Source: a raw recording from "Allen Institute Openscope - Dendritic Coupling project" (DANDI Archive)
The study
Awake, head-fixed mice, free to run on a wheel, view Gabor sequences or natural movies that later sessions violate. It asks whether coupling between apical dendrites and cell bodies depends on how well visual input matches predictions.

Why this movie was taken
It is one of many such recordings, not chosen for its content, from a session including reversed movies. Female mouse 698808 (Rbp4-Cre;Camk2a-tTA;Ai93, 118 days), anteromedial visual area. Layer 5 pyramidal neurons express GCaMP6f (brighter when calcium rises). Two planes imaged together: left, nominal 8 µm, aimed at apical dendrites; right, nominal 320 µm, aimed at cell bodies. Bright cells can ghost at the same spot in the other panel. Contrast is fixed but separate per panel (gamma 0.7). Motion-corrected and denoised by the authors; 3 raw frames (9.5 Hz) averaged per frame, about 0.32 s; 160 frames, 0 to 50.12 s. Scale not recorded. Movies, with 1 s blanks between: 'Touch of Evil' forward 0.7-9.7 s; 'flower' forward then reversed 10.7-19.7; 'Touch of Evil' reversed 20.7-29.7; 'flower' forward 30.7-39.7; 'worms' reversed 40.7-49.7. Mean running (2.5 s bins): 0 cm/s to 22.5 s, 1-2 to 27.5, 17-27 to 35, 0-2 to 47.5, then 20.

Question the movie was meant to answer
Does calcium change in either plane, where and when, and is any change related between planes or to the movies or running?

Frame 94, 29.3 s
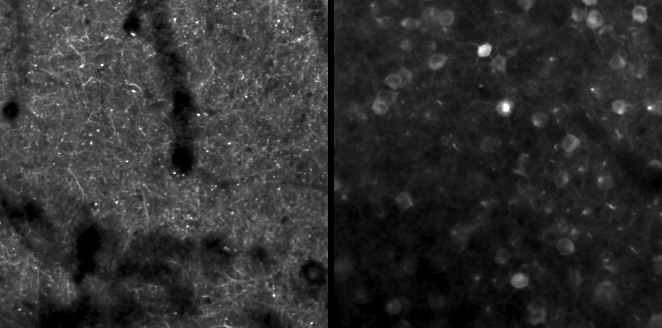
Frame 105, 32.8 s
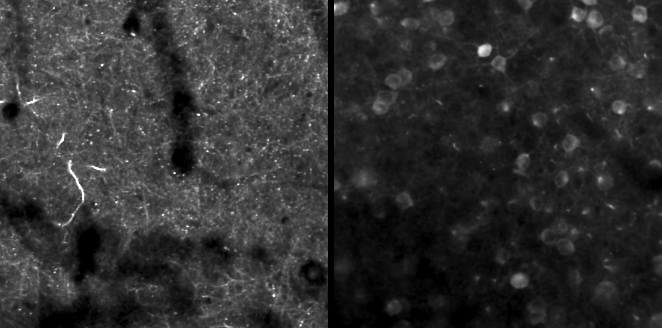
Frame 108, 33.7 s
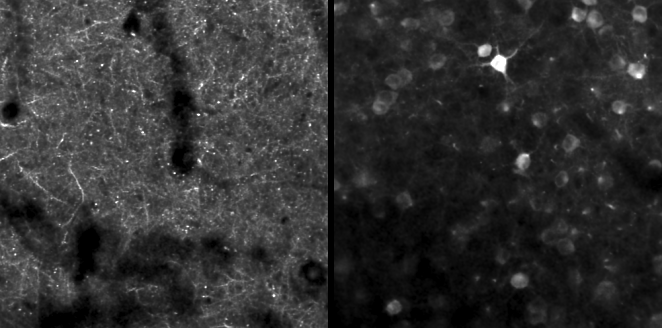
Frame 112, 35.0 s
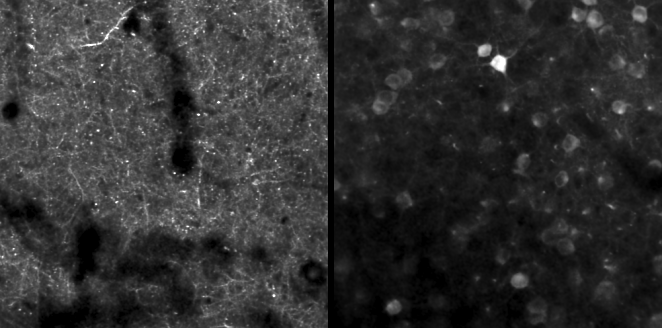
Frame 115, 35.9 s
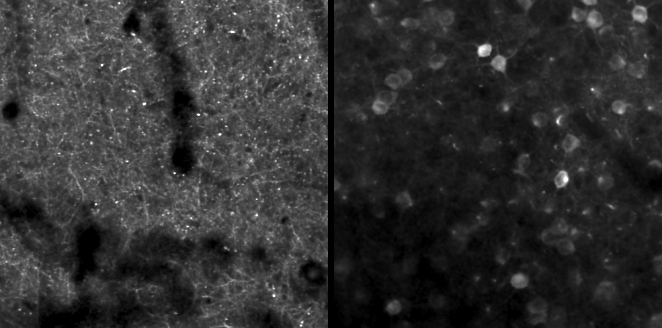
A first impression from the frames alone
A C-shaped soma-like profile appears beside a soma after running starts, persists for about 10 s, and faintly returns in the next run: possible axial tissue shift. In the close-ups the soma is a clear full ring early on. From about 28.4 s an arc appears beside it, is plain at 29.9-40.0 s, and the soma itself looks flatter and dimmer with mainly its lower part visible. By 41.3-42.9 s the arc has largely gone and the ring is back; faint arcs and a dimmer soma return at 47.9-50.1 s. Fast running falls at 27.5-35 s and after 47.5 s. One profile appearing as its neighbour loses its outline fits a small focus change better than firing, and lateral motion correction cannot remove that. The alternative is a weakly active neighbouring cell with running-linked or post-running calcium. Either reading matters: axial shift would contaminate comparisons of running and tuft-soma coupling. Persistence after running means the shift, if real, relaxes slowly.

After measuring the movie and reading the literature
A dim neighbouring cell lights up near running
A C-shaped outline that appeared beside a nerve cell around a bout of running is best explained as a separate, normally dim nerve cell becoming active, although a small added focus shift cannot be ruled out.

What this movie cannot test comes first: without a z-stack, an activity-independent channel or repeated runs, focus and activity cannot be fully separated, and one long bout overlapping film changes cannot assign a cause.

A faint C-shaped outline does appear beside the upper of two somata, is strongest at about 30-40 s, fades, and returns weakly at the end. The first reader preferred axial tissue shift. The pixels favour activity in a second cell.

Subtracting the resting image leaves a soma-sized patch as large as its neighbour. The C is a ring whose open side touches the neighbour, the usual look of a nucleus-excluding GCaMP neuron (established knowledge).

The time course is not just a slow drift. Steps ride on a plateau. In 5 of 7 the footprint matches the plateau (r 0.81-0.90, against a 95th percentile of 0.31 for non-event pairs), including one at 3.2 s with the wheel still. In 2 of 7, at 40.4 and 43.8 s, it does not, and these may be bleed from adjoining cells. Focus jumps in one direction should change 100 static puncta in a repeatable way; across the 7 steps they share no signature (mean r -0.06, p 0.97).

The neighbour keeps its outline as far as I can measure. It fires at about 18, 24.5 and 27.5 s, then rests; its quiet profile before and during the arc correlates at 0.991, like two early rest periods at 0.993. The test would miss a blur of about 1 pixel.

Some measurements go the other way. Puncta dispersion exceeded its rest limit in 3 of the 5 matching steps, though not the limit of quiet windows in the same later period. Static puncta changed more in both planes during the run than at rest, and the change weakly resembles that at the second run (r 0.24). In another session of this animal the shallow plane reshuffled when running dropped. A small axial part of the pedestal is therefore not excluded. Axial shifts of microns in running mice are documented, most damaging for sub-micron boutons.

Several other somata rise around this run, each with its own transients, and running-linked diversity is known in AM. In 4 of 4 other movies opened, spots dim at baseline later rise, including where the mouse never ran. Frame averaging cannot make a ring; denoising could lengthen a plateau.

Verdict: a real profile, misdescribed in two respects; the axial-shift reading is not supported as its main cause, and the biology is ordinary. The touching cells' traces should be unmixed.

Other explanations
1. Axial shift as the main cause of the profile (first reader's choice): about 0.06. FOR: slow trace follows the run with a lag; static puncta change more during the run than between rest epochs (MAD of log ratio 0.16 deep and 0.23 shallow, against 0.10-0.12 and 0.12-0.16); image correlation falls in both planes; weak shared puncta change across both runs (r 0.24). AGAINST: fast steps with no common puncta signature, a pre-run event with the same footprint, neighbour profile nearly unchanged, deep-plane median puncta change only -0.02. The no-running movie reaches 0.13 and 0.20 on the same measure, so much of the excess may be activity.
2. Mixed: real transients plus a small axial contribution to the pedestal: about 0.15, overlapping the main reading. Not excluded. Puncta in the shallow plane of rec_15985745 reshuffle (MAD about 0.33) when running drops near 30-35 s, which may be run-linked focus change in the same animal.
3. Bleed from the neighbour or upper cell as the main cause: about 0.02. The two unmatched steps (40.4, 43.8 s) may well be bleed: the 40.4 s map centres on the upper cell and the neighbour fires at 43.8 s. The 14.5 s bump matches the upper cell.
4. Ghost from the shallow plane: about 0.01; no matching C-shape there.
5. Denoising artefact as the source: about 0.01; it could smooth the plateau in time.

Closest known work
Nearest: PMC8967903 (passages opened): Allen imaging including Rbp4 layer 5 and AM; many cells positively and many negatively tuned to running. Same: running-linked diversity in AM. Differs: population tuning, not a single dim cell. Nothing of general interest is left as new, only this one example.
PMC7318612 (passages opened): axial shifts of several microns in running mice dim one structure and brighten another. Same: the artefact proposed. Differs: boutons under 1 um, with a separate vessel channel; says larger structures change relatively little.
PMC6974354 (passages opened): locomotion raises layer 5 activity without changing soma-tuft coupling. Differs: V1.
PMC11281783 (passages opened): running-state cholinergic signal; acetylcholine enhances layer 5 responses. Differs: mechanism, visual cortex with virtual reality.
PMC8815790 and PMC5823956 (abstracts only): neighbouring cells contaminate traces; same problem for adjoining cells.

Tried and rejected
High-pass focus energy: rises with calcium events at rest as well, so not a focus measure. Dark-vessel area in the shallow plane: falls from about 6500 to 5600 px from 22 s on, but follows baseline brightness and perhaps vessel calibre, and changed before the fast run; ambiguous, not counted for either side. Whole-field correlation with the slow arc trace: an excess of negative pixels (0.013 against 0.007 or less for shifts) forms halos round bright cells, made by local background subtraction. Epoch image correlation cannot separate activity from focus. My first draft said puncta stayed at rest level during events; that held only for the 30.0 s step in one time window, not in the wider windows of a check, and is withdrawn. The rec_15985745 shallow plane is a possible, unproven positive case for the puncta measure. rec_15984274 was too noisy for the correlation matrix. The emergence detector is crude. Excerpting and averaging: 0.32 s frames of three raw frames cannot create a localised ring; temporal denoising could smear steps into a plateau; the excerpt holds too few runs for any running claim.

